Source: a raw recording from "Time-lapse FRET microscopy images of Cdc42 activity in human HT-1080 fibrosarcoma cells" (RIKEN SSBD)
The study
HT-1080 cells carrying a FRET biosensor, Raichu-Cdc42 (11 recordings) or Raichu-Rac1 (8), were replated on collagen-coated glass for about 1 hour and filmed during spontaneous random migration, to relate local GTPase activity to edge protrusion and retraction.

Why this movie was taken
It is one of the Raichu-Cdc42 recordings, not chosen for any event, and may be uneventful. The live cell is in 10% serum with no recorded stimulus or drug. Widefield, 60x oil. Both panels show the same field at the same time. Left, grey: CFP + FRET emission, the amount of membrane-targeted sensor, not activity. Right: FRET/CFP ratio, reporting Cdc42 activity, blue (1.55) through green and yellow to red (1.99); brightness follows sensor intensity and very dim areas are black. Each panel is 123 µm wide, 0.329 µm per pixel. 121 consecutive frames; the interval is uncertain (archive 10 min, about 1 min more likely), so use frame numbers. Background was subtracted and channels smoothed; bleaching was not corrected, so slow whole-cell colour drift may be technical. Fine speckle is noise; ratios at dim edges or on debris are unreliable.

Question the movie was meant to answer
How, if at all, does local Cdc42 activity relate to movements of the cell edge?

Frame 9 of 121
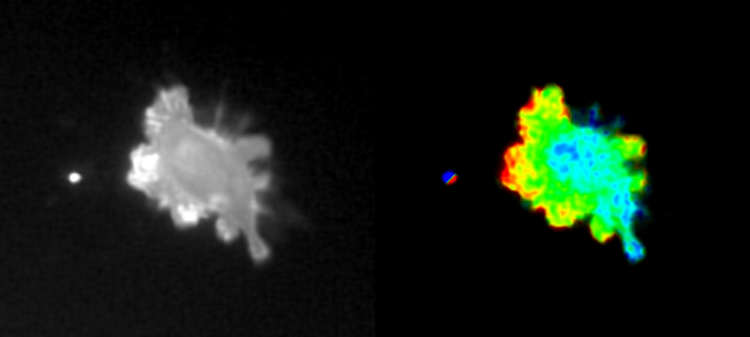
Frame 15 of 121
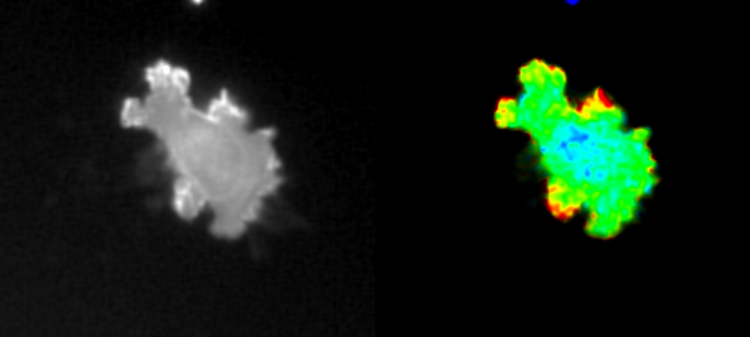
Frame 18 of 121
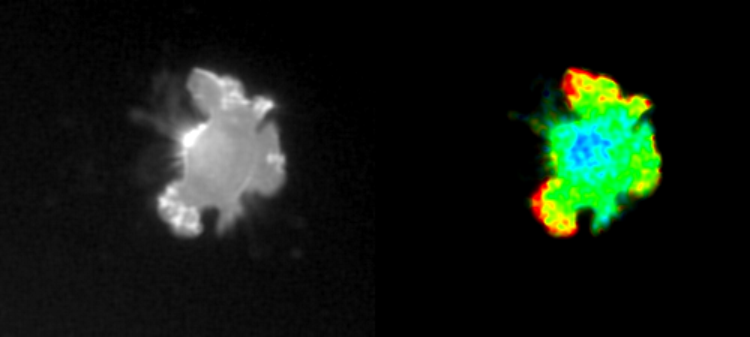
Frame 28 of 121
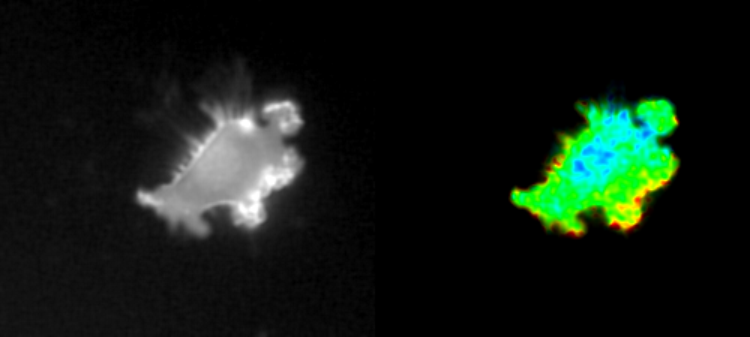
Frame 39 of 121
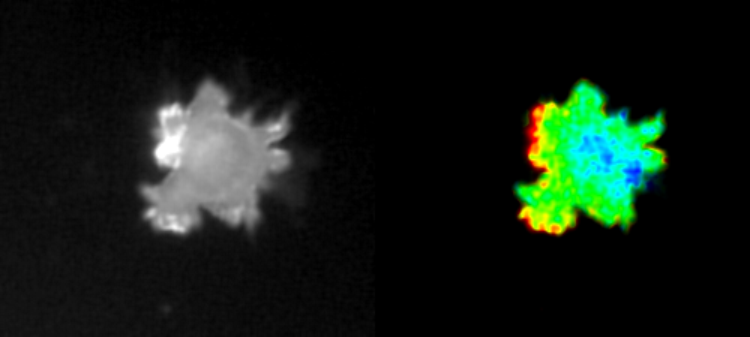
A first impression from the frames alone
Cdc42 falls while a lobe is still extended, one or two frames before abrupt collapse, but peaks with or just after advance. Seen: several lobes dim at nearly full length and then collapse to fibres. The summary's edge measurements give the same order: still edges about to pull in lose activity first, edges that stay put do not, and three other untreated cells agree. Known: in breast cancer cells and fibroblasts Cdc42 peaks after edge velocity (PMC10297213), while PDGF-stimulated fibroblasts kept Cdc42 active during retraction (PMC4766498). Inference: GAP action or GEF loss may permit retraction, with Cdc42 sustaining lobes more than starting them. The cause is open, and narrowing sometimes comes first or alongside.

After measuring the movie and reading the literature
Cdc42 often fades shortly before a lobe collapses
In four crawling cancer cells the Cdc42 signal fell inside 116 of 120 freshly advanced edge patches just before they were lost, but it also fell, about half as much or less, in 207 of 252 that stayed, so the fading is mostly the normal fall after an advance.

HT-1080 cells crawl by pushing out lobes, holding them briefly and pulling most back. The first reader saw lobes lose Cdc42 signal while still out, just before collapse. The pixels bear that out: across four cells 166 of 196 collapsing lobes fell in their last two frames, and the named lobes did so at or near full size, though two were weak.

What decides the meaning is the control. Among patches that had recently advanced, 116 of 120 that were then lost fell, but so did 207 of 252 that stayed. "Edges that stay put do not" is therefore wrong for edges that have just advanced. The difference is one of size: lost patches fell about two to three times as far, in four of four cells. Matched still edges agree, with smaller effects in the three other cells, where the excess is confined to the last frame and is not robust in cell08 or cell10 under a stricter rule.

Is the surround already pulling in? In 152 of 257 losses it was. In the remaining 105 the fall was still present in 91, so visible nearby retraction is not the whole explanation. Yet geometry, edge history, intensity and sharpness predict collapse almost as well without the ratio: 0.851 to 0.883 in the main movie, hardly any gain elsewhere, and no clear gain from ratio up to one frame earlier. At quiet, still edges only 10-15% of large falls lead to large retraction within two frames; without that restriction 30-71% do at very still edges, well above base rate.

Optics could contribute, since widefield images sum through lobe thickness and there is no inactive sensor. Against that, the excess survives intensity matching, intensity lags movement by more frames than the ratio does, and the lag persists 2.5-5 um inside. Excerpting is not the cause: all frames were used.

The simplest account is that Cdc42 trails the protrusion cycle, peaking with or up to two frames after advance and decaying through the stall. The extra fall before loss is seen; whether it permits collapse or reports contraction under way is untested and cannot be resolved at this sampling.

The matched paper reports the average lag in 11 cells, retraction preceding inactivation, and a derivative-like response that implies falling Cdc42 goes with retraction. An earlier HT1080 study and a breast cancer cell study agree in direction; PDGF-stimulated fibroblasts keep Cdc42 active instead. What is left as new is the event-level comparison of lost and staying patches: a modest addition.

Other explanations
These are not exclusive; 1-3 concern the extra fall.

1. Cdc42 loss (GAP action or GEF loss) permits collapse: about 0.15. For: 91 of 105 losses with an unshrunk surround still fell. Against: little or no added prediction; most quiet-edge falls are not followed by collapse; no perturbation.

2. Contraction or retraction nearby starts first and lowers Cdc42: about 0.25. For: surround already smaller in 152 of 257 losses, and mean local area falling before the edge point moves in 4 of 4. Against: the fall is as large or larger with an unshrunk surround in 4 of 4, though a check's quiet-edge main-movie value is imprecise (-0.035 +/- 0.020, 15 frames). Contraction without area loss is not visible here.

3. Optical artefact (thickness, lift, focus, sequential channels, projection of a thick lobe in widefield): about 0.1. For: fast debris has split colours; sensor intensity also falls (-0.07) and in cell10 predicts nearly as well as ratio (AUC 0.67 vs 0.71); sharpness falls just before collapse. Against: excess survives intensity matching; intensity lags velocity by 2-3 frames, the ratio by 0-2; lag holds 2.5-5 um inside; exposures 0.2-0.4 s.

4. Bleaching, clipping, repeated frames: rejected.

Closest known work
Nearest: PMC4669460 (opened in passages): same cells and sensor, probably the same recordings. Same: activity lags edge movement, with a differentiator response. Left as new: alignment to collapse, and the size difference between lost and staying patches.

PMC2573959 (opened): HT1080 Raichu sensors, 1 min intervals; morphology precedes Rac1 or Cdc42 activity by 6-8 min. Same direction, longer lag, no collapse alignment seen in passages read.

PMC10297213 (opened): MDA-MB-231; Cdc42 and Rac1 peak after edge velocity. Same principle, other cells.

PMC4766498 (opened): REF52 fibroblasts; Cdc42 stays active in PDGF-evoked stalling and retraction, the opposite at retraction, under stimulation.

PMC8942371 (opened): Rac1 and RhoA aligned to protrusion and retraction onset; closest method, no Cdc42.

PMC10881163 (opened): Cdc42 activity absent from retracting fibroblast tails, high at keratinocyte trailing edges; no timing before collapse.

PMC10724141 (opened in passages): Rac coupled to protrusion, Rho activated in retraction; nothing found on Cdc42 before collapse.

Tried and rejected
- Bleaching, clipping and repeated frames as causes: rejected.
- Sensor intensity as a sham predictor: weaker in the main movie and cell08 (AUC 0.56 vs 0.76-0.78), closer in cell03 (0.65 vs 0.78), nearly equal in cell10 (0.67 vs 0.71).
- Rim-only motion artefact: lag unchanged 2.5-5 um inside, except cell10's peak moves to 0.
- Cdc42 "sustains rather than starts" lobes: not supported as a general claim; a residual rise precedes advance in cell03 and cell08 (+0.023, +0.010) but not in the main movie or cell10.
- Persisting-lobe controls in a check were too few outside the main movie (1, 0 and 6), so a check repeated the test with recently advanced patches.
- In cell10, losses whose surround was already shrinking showed almost no fall (-0.002, 22/36).
- A check had a syntax error and a check failed on missing values; a check is the complete run.

